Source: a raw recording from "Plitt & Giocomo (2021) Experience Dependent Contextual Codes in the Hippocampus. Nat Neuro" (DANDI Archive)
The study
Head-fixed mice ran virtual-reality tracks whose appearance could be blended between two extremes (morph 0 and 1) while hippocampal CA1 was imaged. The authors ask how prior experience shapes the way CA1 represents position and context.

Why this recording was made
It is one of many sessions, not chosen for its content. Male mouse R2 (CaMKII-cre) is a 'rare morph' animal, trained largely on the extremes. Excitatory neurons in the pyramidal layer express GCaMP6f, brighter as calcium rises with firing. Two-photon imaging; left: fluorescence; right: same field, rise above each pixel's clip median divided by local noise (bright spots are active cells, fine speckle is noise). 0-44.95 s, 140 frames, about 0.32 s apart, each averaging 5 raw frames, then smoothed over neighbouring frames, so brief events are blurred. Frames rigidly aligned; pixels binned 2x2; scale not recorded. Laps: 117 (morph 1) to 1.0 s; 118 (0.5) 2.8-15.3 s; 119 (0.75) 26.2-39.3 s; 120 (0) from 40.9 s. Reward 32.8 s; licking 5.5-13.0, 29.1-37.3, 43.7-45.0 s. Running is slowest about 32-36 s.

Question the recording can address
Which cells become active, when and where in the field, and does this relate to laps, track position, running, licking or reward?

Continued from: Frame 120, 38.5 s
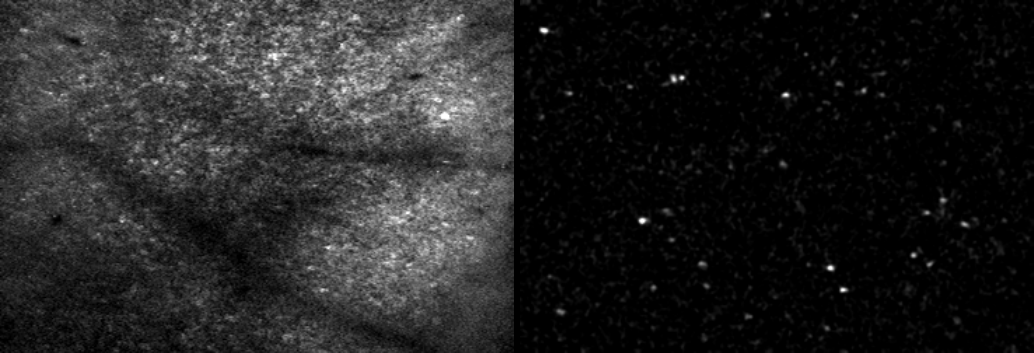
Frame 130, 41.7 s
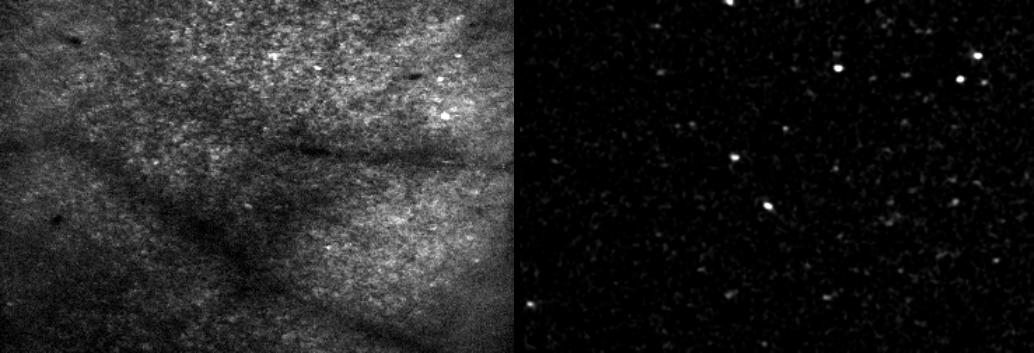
CA1 closes lap 119 with end-of-track cells from earlier laps, repeats part of a post-track sequence, and builds a new ensemble around the start of lap 120 (morph 0). The two low-patch cells active at 38.5 s fade by about 39.1 s; neither is one of the low-patch cells seen late on lap 118. At 38.8-39.5 s three more late lap-117 cells return, one beside the other above the shadows and one farther left. Two of them also closed lap 118, so these follow the track's end across three morphs. In all, nine of about twenty late lap-117 cells return late on lap 119, but only three did on lap 118. Morph 0.75 thus seems mapped more like morph 1 than 0.5 is, though one pass per lap and different running speeds leave this tentative.

Just after the track ends, a left dim-region cell dominates at 39.5-40.1 s; it also fired within about a second of lap 118's end. A cell lower in the dim region is strong at 40.4-41.1 s, having fired one to two seconds after each earlier lap, including one followed by no immediate new lap. It is therefore tied to the track's end rather than the next start. Its companion in the upper patch is not the one seen before lap 118.

By 41.7 s a largely new, scattered group is strong, mostly above the shadows, without licking.

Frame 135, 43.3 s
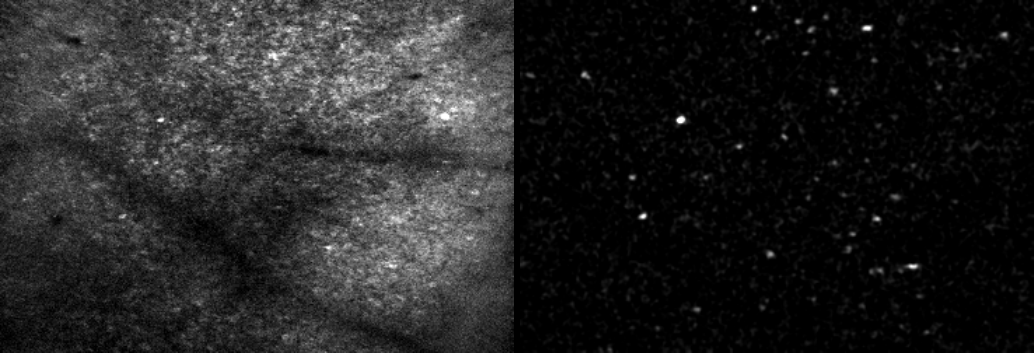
CA1 replaces the opening ensemble of lap 120 (morph 0) in overlapping steps, as expected if the mouse is moving through successive place fields. An upper cell and one between the vessel shadows are still strong at 42.0 s but nearly gone by 42.4 s. The upper-right pair fades less evenly: one member is already weak then, while the other lasts about one more frame.

A cell near the patch's right edge bridges the change, strong at 42.0-42.4 s and waning by 43.0 s. A cell just below the right-hand shadow is briefer, clearest at 42.7-43.0 s. Meanwhile an upper-left cell rises and stays strong to 43.3 s, when others at the top, in the left dim region and low in the patch are also active. The dim-region cell is the one that dominated just after lap 119 ended, so it is not an exclusive between-lap cell and may have a field on this track.

Low-patch activity this early in the lap shows that this region is not reserved for late-track fields; the cell is not one of the late-lap cells seen there before. No licking occurs yet, so it cannot drive these handovers.

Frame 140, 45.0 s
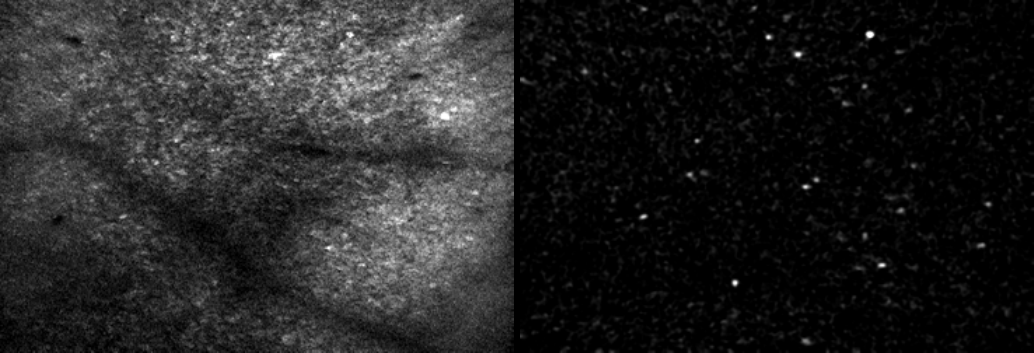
CA1 briefly enlarges its active ensemble on lap 120, then thins it through overlapping handovers. At 43.7 s, the upper-left, left dim-region and low-patch cells are still strong as new cells rise above the vessel shadow; by 44.0 s about fifteen to twenty are active, including a close pair between the shadows and a brilliant upper-right cell. One of that pair is the cell that fired just below the right-hand shadow at 42.7 s, so it is active twice within two seconds. By 44.3 s the upper-left cell has gone and the low-patch cell is weak. A pair above the shadow declines in turn, while three top cells persist and a new cell low beside the oblique shadow appears by 44.6 s. The near-identical final two frames add little independent evidence, probably because smoothing runs out of data.

Licking starts at 43.7 s, but some of these cells were faintly active at 43.3 s, so it probably did not trigger them. It begins 2.7-2.9 s into all three laps, near 190-215 cm, so licking and track position remain hard to separate. Only this opening of morph 0 was recorded, so late-track fields in that context remain untested.

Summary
CA1 pyramidal neurons carried activity through small, scattered, overlapping ensembles, as expected of place cells activated in turn during running. GCaMP6f decay and smoothing prolong each signal, so the underlying firing was probably briefer. Late lap-117 cells were near baseline by 1.6 s. Lap 118 (2.8-15.3 s) brought repeated handovers, including one within about 0.6 s near 7.4 s, and a two-cell phase at 11.3-12.6 s, when the mouse was slow and crossing little track.

After lap 118, CA1 fell nearly quiet but recruited new cells from 15.8 s and kept changing ensembles during fast running until lap 119 began at 26.2 s, including a near-common onset at 24.3-24.6 s. Lap 119 brought further turnover, a persistent trio before reward, a new set by 33.6 s, and almost no active cells at 34.6-35.9 s. Activity recovered from 36.2 s, and the lap ended with many of the cells that ended lap 117. Lap 120 opened with another scattered series, peaking at fifteen to twenty cells at 44.0 s. Neighbours often differed in activity, as expected where CA1 place fields lack local clustering (PMC12933062).

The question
Largely. Active sets are small and spread across the whole field, and no region is reserved for one lap phase. Some cells repeat with track position: of 14 cells active on both laps 118 and 119, seven peaked within 40 cm of the same place, about three times chance, including one at 298 and 296 cm. Elapsed time in the lap often matches too. Of about twenty late lap-117 cells (morph 1), nine returned late on lap 119 (morph 0.75) but only three on lap 118 (morph 0.5), with fewer than two expected by chance. This fits morph 0.75 being mapped like morph 1, but each lap was sampled once and speeds differed. Turnover during continuous licking shows that licking alone cannot select cells. Gap activity shows that track position is not required. Only one reward occurred, so reward cells cannot be identified.

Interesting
1. A dim-region cell fired one to two seconds after each of three laps ended, whether or not another lap followed soon. A second fired within about a second of the end of laps 118 and 119, but also later on lap 120. CA1 may generate a sequence anchored to the track's end that follows time or distance run. The recurrence is clear; the code is not. Comparing many gaps at different running speeds would separate time from distance.

2. Detectable activity nearly stopped at 34.6-35.9 s while licking continued and focus held. Stillness alone is a weak explanation: in another recording of this mouse, one to ten cells stayed active through a stop without reward at 14-18 s. Reward does not always silence the field either: that recording's rewards were followed by several active cells, whereas another mouse had about one second of silence soon after its reward. Stopping and consumption may jointly favour ripple-associated bursts too brief to see here. The cause is uncertain; faster imaging with field-potential recording and unrewarded stops would test it.

3. One very bright cell above the right-hand shadow showed no strong rise. High GCaMP expression, with altered calcium handling or poor health, could explain this; so could plain silence in these contexts. My confidence in the cause is low. Longer recordings, checks for nuclear filling, and stimulation would distinguish these.

